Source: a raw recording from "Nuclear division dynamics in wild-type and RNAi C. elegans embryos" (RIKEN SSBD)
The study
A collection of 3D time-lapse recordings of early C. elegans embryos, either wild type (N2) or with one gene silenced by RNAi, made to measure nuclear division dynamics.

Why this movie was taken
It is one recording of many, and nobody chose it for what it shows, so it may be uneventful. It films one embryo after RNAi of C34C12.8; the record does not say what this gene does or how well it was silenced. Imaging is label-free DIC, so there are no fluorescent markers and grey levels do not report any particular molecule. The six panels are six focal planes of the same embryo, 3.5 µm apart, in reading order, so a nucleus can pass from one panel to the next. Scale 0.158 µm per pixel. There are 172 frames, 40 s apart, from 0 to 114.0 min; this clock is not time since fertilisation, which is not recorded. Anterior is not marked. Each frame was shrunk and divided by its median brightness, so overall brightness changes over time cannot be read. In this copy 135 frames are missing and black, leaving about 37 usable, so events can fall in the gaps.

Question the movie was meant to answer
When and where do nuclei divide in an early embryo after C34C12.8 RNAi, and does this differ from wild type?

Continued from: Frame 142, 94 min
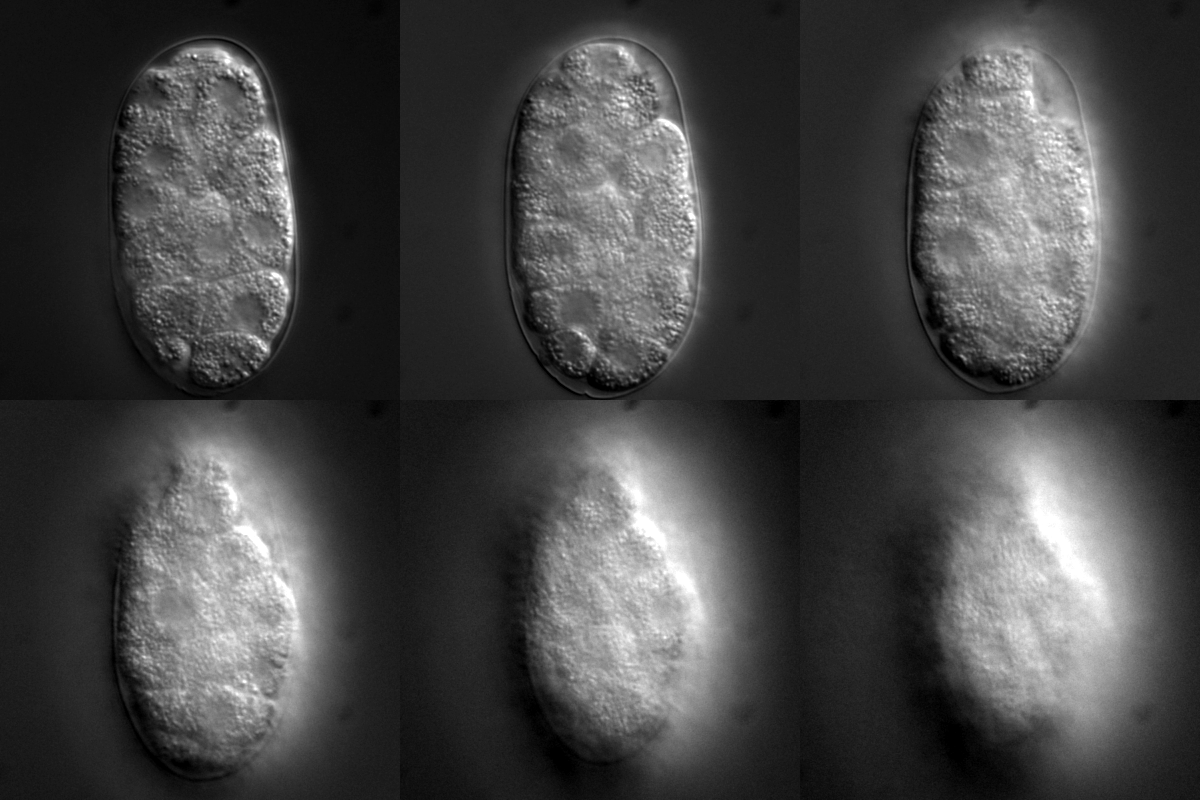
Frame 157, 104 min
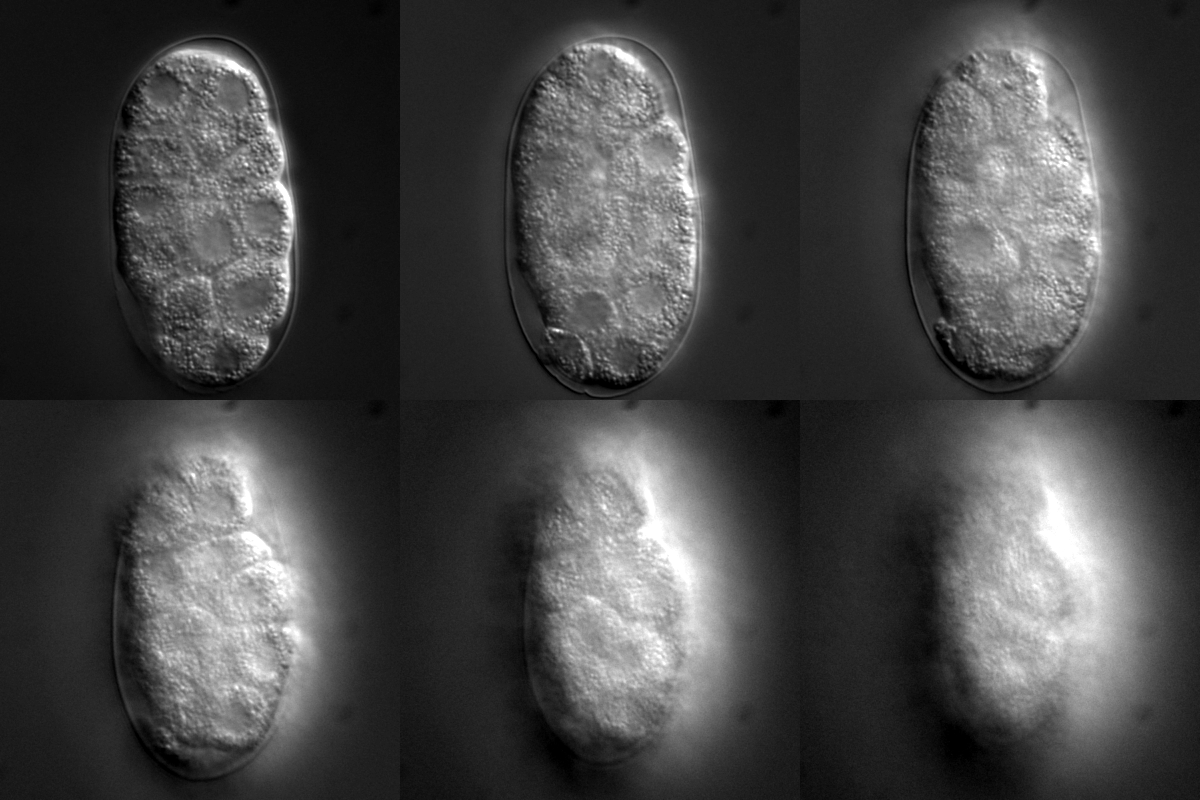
The AB descendants are mostly in interphase, rebuilding their nuclei after the last round. The two most anterior nuclei, hazy at 94 min, are now round and distinct, and others remain on the flank and in the interior. The outer flank has become scalloped as individual cells bulge, and deeper cells now show sharply curved borders. Mitotic rounding is possible, but I see no certain spindle or new daughter pair.

P3's division is now better supported. The small rounded profile beside the posterior tip persisted through 99 min as a bordered cell with a smooth centre, then became wedge-shaped against its neighbour. It is therefore probably P4 rather than a bleb, and the neighbouring presumptive D also has a nuclear zone.

Just anterior to P4, the embryo's surface has withdrawn from the eggshell, and the crisp nucleus there sits slightly farther inward. In wild type, gastrulation begins at the 26-cell stage with ingression of the two E daughters (PMC3583717), which is about this stage and place, so this may be early gastrulation, but simple cell rearrangement could explain it. Cell order and arrangement still show no evident defect.

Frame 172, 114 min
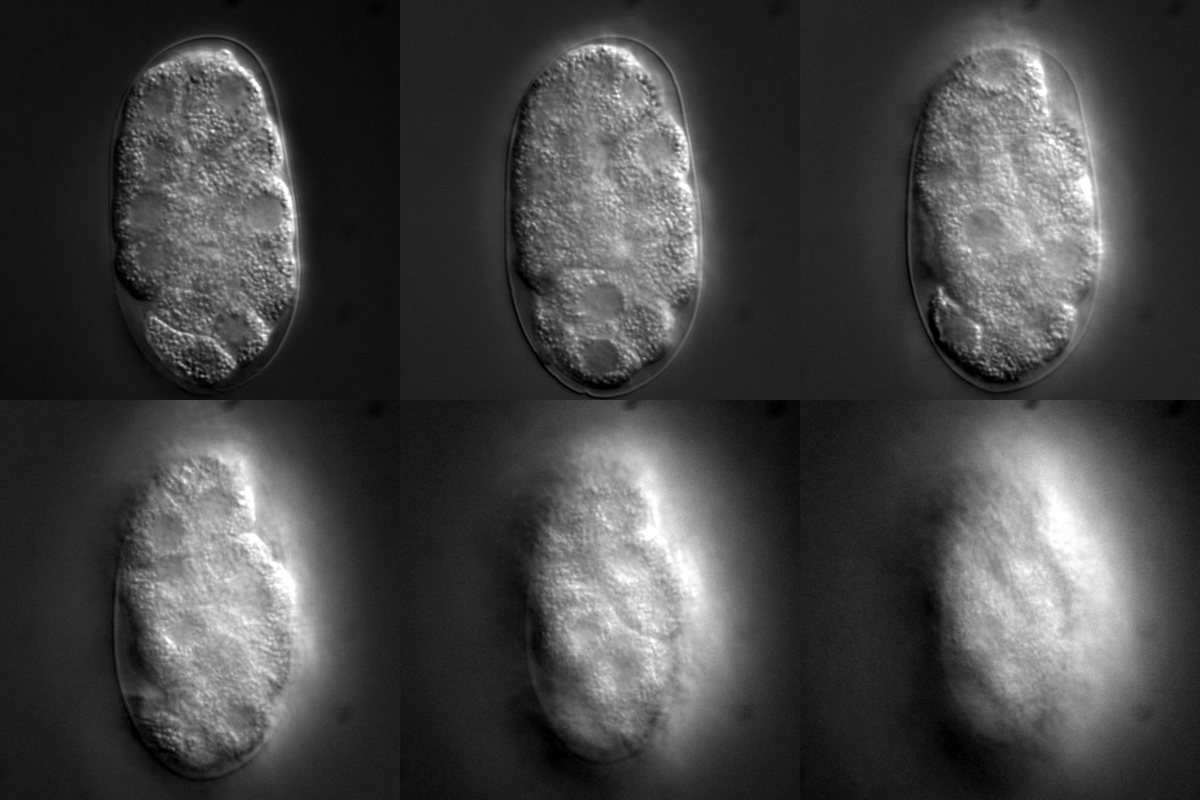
The embryo is still dividing and repacking in its interior, while the posterior cells draw together as a group. The large central nucleus prominent at 104 min has been replaced by granular cytoplasm, and the big one a few focal planes deeper by a smaller round nucleus of about 5 µm slightly farther anterior. Division is a likely explanation, but displacement across planes is possible and I cannot assign sisters. Elsewhere, round nuclei on both flanks show cells in interphase, while most anterior ones have lost their sharp edges, perhaps as AB descendants approach their next mitosis.

The presumptive P4 remains a smooth-centred, sharply bordered wedge, now clearest one plane deeper. It shows no division, fitting P4's long wild-type cycle. Presumptive D beside it has a crisp nucleus.

The surface withdrawal anterior to P4 has persisted as a deeper flank cleft, but the nearby crisp nucleus has moved only 1–2 µm and no cell is clearly enclosed. Early gastrulation therefore remains possible but unproven. About 103 min after the zygote's envelopes broke down, the embryo holds visibly fewer and larger cells than two N2 embryos at the same age. Division order looks normal, but the pace is slow.

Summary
The embryo divides a fixed volume of cytoplasm without growing. In wild type, PAR polarity makes these divisions unequal and asynchronous. At 0 min the zygote was deeply constricted, most likely by pseudocleavage. The furrow relaxed by 9 min, the joined pronuclei centred by 10 min, and their envelopes probably broke down by 11 min. Anaphase and cytokinesis, unseen between 11 and 19 min, gave a larger AB and a smaller P1.

AB entered anaphase at about 32 min and P1 by 35 min, producing four cells by 39 min. ABa and ABp divided across the embryo's depth at about 50–53 min, EMS cleaved at about 56 min, and P2 probably divided before 68 min. Further AB rounds probably ran at 68–71 min and around 90 min. MS and E probably divided around 78–87 min, and P3 between 87 and 93 min. Changing cortical tension and adhesion probably drove the repacking between divisions. By 114 min small cells filled the eggshell, and a sharply bordered presumptive P4 lay near the posterior pole.

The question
The movie answers the question partly. It places the early divisions well: lengthwise for the zygote (11–19 min), crosswise for AB and oblique to lengthwise for P1 (32–39 min), through the depth for ABa and ABp (50–53 min), and along the anterior–posterior axis for EMS (56 min). AB divides before P1, and the AB daughters before EMS and P2, as in wild type.

Order and axes look normal, but the pace is slower than in N2 embryos of the same collection. The zygote's envelope breakdown to AB anaphase took 20–22 min (15–16 in three N2), and AB anaphase to that of its daughters 18–21 min (13–14 in four N2). The AB round giving eight AB cells came 57–61 min after zygote envelope breakdown (43–44 in two N2), and the following round about 20 min later (17 in two N2). A second C34C12.8 embryo took about 20 min for that last interval, so it may be slow too.

The cause is not shown: temperature and knockdown are unstated, and the N2 movies date from about three years earlier. After about 60 min, gaps and overlapping cells make times approximate and many lineage names inferred.

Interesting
1. The cycles were roughly 1.2 to 1.5 times longer than in N2, without a change in order. I am sure of the difference between recordings, not that RNAi caused it. Control and RNAi siblings filmed side by side at one temperature would test it, with a histone marker to show which phase lengthens.

2. The zygote had a very deep waist and a side lobe at 0 min, yet recovered by 9 min. This could reflect strong but self-limiting actomyosin contraction. The second C34C12.8 embryo was also deeply constricted at its start, but the N2 recordings examined begin after this stage, so a link to RNAi is unknown. Furrow depth could be compared across control and RNAi siblings, with NMY-2::GFP to follow myosin.

3. P2 changed its contacts, moving toward ABp by 50 min and back toward EMS by 53 min, then opening a cleft beside E by 56 min. Neighbouring mitoses may push it and alter signalling contact. I am fairly sure of the movement, not of its cause. Membrane labelling, with selective mitotic delay of neighbours, would test this.

4. Presumptive P4 became a sharply bordered wedge beside a persistent cleft from 104 to 114 min. The cleft may mark early E-cell ingression or local differences in adhesion. I am moderately sure of P4's identity and unsure about gastrulation. PGL-1 and END-1 reporters with a membrane marker, filmed longer without gaps, would settle it.

